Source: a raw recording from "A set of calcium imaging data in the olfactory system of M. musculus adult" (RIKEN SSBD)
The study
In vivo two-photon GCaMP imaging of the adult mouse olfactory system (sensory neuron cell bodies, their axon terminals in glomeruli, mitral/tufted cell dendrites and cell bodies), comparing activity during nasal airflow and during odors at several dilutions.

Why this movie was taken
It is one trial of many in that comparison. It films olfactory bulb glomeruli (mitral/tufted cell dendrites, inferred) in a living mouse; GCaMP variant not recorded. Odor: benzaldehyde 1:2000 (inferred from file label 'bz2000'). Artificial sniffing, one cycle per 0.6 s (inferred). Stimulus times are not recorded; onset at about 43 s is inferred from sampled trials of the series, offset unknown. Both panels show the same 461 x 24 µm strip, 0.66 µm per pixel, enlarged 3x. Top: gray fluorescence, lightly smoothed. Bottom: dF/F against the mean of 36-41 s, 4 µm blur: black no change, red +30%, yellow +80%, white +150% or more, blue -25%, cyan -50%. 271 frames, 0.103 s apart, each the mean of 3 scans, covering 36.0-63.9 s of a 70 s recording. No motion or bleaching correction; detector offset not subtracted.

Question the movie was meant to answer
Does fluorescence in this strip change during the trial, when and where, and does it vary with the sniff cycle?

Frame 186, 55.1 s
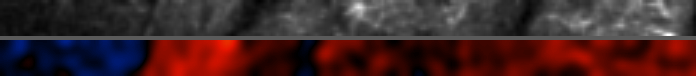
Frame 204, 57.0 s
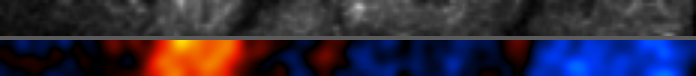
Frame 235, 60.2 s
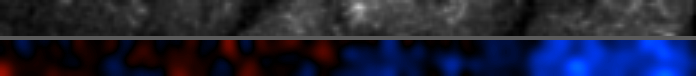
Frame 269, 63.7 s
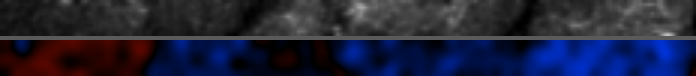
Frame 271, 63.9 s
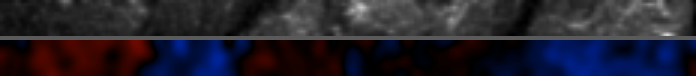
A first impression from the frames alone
A large, sniff-gated second response in one glomerulus after the stimulus response has collapsed. Seen: this tuft sinks to about 10% above its mean at 56.1-56.3 s, then climbs over several sniffs to 96% at 57.7 s. It crests again near 58.3 and 58.8 s and is back at its mean by 60.2 s, with neighbouring glomeruli at or below their means. My notes record no such event in the companion airflow recording. Inference: candidates are lingering odorant or a metabolite still gated by inhalation, a sensory off-response, or release from inhibition. A dip followed by growth over several sniffs is not simple washout, which should only decay, so two opposing processes may overlap. The stimulus offset time is unrecorded, so a second odor or airflow event cannot be excluded.

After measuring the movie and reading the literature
One smell unit fires again after odor ends
In one recording of a mouse smelling benzaldehyde, one processing unit of the olfactory bulb quieted when the stimulus seemed to end and then surged again for about three seconds, in time with the sniffs, while a nearby unit nearly stopped following the sniffs; such "off" responses are already known, and leftover odor may simply be driving this one.

The cause is untested: this is one event, in 1 of 4 glomeruli, in the only benzaldehyde trial available. Repeats, dilutions, blanks, valve logs and receptor-axon imaging are missing.

What is seen is solid. Glomerulus G2 peaks at 44.6 s, declines over ten seconds, misses a sniff crest near 55.9 s and falls to +0.25 at 56.2-56.3 s. It climbs over three sniffs to +2.22 at 57.7 s, about half its first peak and 26 baseline SDs, and returns to baseline at about 60.4 s (gray-panel units, detector offset unknown). Of 34 columns across the strip, only those in or bordering G2 rise. Shifts are sub-pixel in this window, frames are not repeated, G2 is unsaturated, and the pattern resembles the first response. Averaging three scans per frame cannot produce it.

The same strip under increased airflow alone shows no second peak (0 of 1), although G2 responds to the flow. The event therefore probably needs odor.

Sniff phase adds a clue. Before the stimulus G2 crests with its neighbors. Airflow alone delays G2, G4 and G5 together. In the odor trial G2 instead advances by about 40-50 degrees while G4 and G5 are delayed. In the second response G2 is still early (141±5 degrees, baseline about 200; 5 of 5 sub-columns), and injected test phases are recovered within 1 degree. G5 meanwhile nearly loses sniff modulation (0.012-0.016 against 0.051-0.057 with airflow alone), then partly recovers; G4 keeps its modulation, so sniffing continued.

I infer that something odor-dependent lasted about four seconds past the flow step. Residual benzaldehyde acting on a sensitive glomerulus, perhaps as receptor neurons recover, is likeliest (about 50%). A circuit OFF response is next (about 33%); G5 falls before G2 rises, so G2 did not start that fall. A delivery transient (about 14%) would fit G4's one large sniff at 56.05 s while G2 skips one.

Several measurements count against lingering odor: the missed sniff, G4's return toward ordinary phase, G5's lack of excitation, and a G2 phase slightly earlier than during odor. Strong excitation of any origin might also advance phase. The first reader was right that washout alone does not explain the shape, but the dip needs no active inhibition.

The probable source paper could not be found. OFF activity in mitral/tufted glomeruli is established: 28 of 500 measurements had ON and OFF responses in PMC8474650; PMC13066794 describes post-odor ensembles largely separate from ON ensembles. What may remain new is the sniff phase of the second response, in one event.

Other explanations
Bulb-circuit OFF response (release from intraglomerular inhibition, with lateral suppression of G5), about 33%. For: ON+OFF mitral/tufted glomeruli are reported and were not seen in sensory input (PMC8474650); G5's loss of modulation parallels the G2 response. Against: G2 was excited, not suppressed, during the odor; early odor phase is kept; G5 is below baseline by 56.0 s (-0.09) while G2 rises only from 56.5 s, so G2's rise did not start it. Untested: no pharmacology, no input imaging.
Second odor or delivery event (valve transient, dead-volume purge, second pulse), about 14%. For: at 56.05 s G4 has an unusually large sniff crest (+0.31; airflow movie +0.08) while G2 misses one, as if clean air intervened. Against: a full repeat of the first stimulus should drive G5 and G4; neither was driven. A weak pulse on a sensitive glomerulus is not excluded.
Airflow or mechanical rebound, about 1%: absent in the airflow control; G4, G5 not driven.
Motion, focus, bleaching, averaging, display or splice artefact, under 2%: confined to one glomerulus, sub-pixel shifts in this window, same internal map, sniff-locked. Each frame averages 3 scans (0.103 s, about 6 frames per sniff), which cannot create a three-second peak in one region; the 24 µm strip can hide events outside it.

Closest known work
Nearest: PMC8474650 (passages read): two-photon imaging of mitral/tufted glomeruli, 28 of 500 measurements with both ON and OFF responses, 2 with OFF only; such dynamics not seen in receptor-neuron input. Same: an ON glomerulus with a second response after offset. Differs: 3 s odors; no sniff phase of the OFF response in the passages read. Left as new: only the sniff phase of the second response (1 event).
PMC13066794 (passages read): mouse mitral/tufted glomerular OFF responses after 5 s odors, proposed release from inhibition. Same: glomerular post-odor activity. Differs: ON and OFF ensembles nearly mutually exclusive and anticorrelated; here the strongest ON glomerulus of the strip is also the OFF one.
PMC3578271 (passages read): OFF responses in juxtaglomerular cells, tied to offset by varying duration. Differs: interneurons.
PMC9352350 (passages read): sensory-input map with a glomerulus tuned to benzaldehyde at very low estimated concentration; makes a sensitive glomerulus plausible; no post-offset peak in the passages read.
PMC8059884 (passages read): some glutamate inputs return slowly after offset; a tail, not a dip and second peak.

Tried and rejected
Motion, saturation, frozen frames: rejected. Airflow-offset rebound: rejected by the companion. Phase bias from the steep envelope: rejected by injected phases. Different dendrites: mostly rejected, map correlation 0.88 with the first response and 0.92 with the airflow peak, though the first sniff favors a top-edge spot. Active inhibition as cause of the dip: not needed, one missed crest plus decay suffices. Two scripts failed (8 partly, 16) and were rerun (12, 21). Enzymatic metabolite: one search, untested.

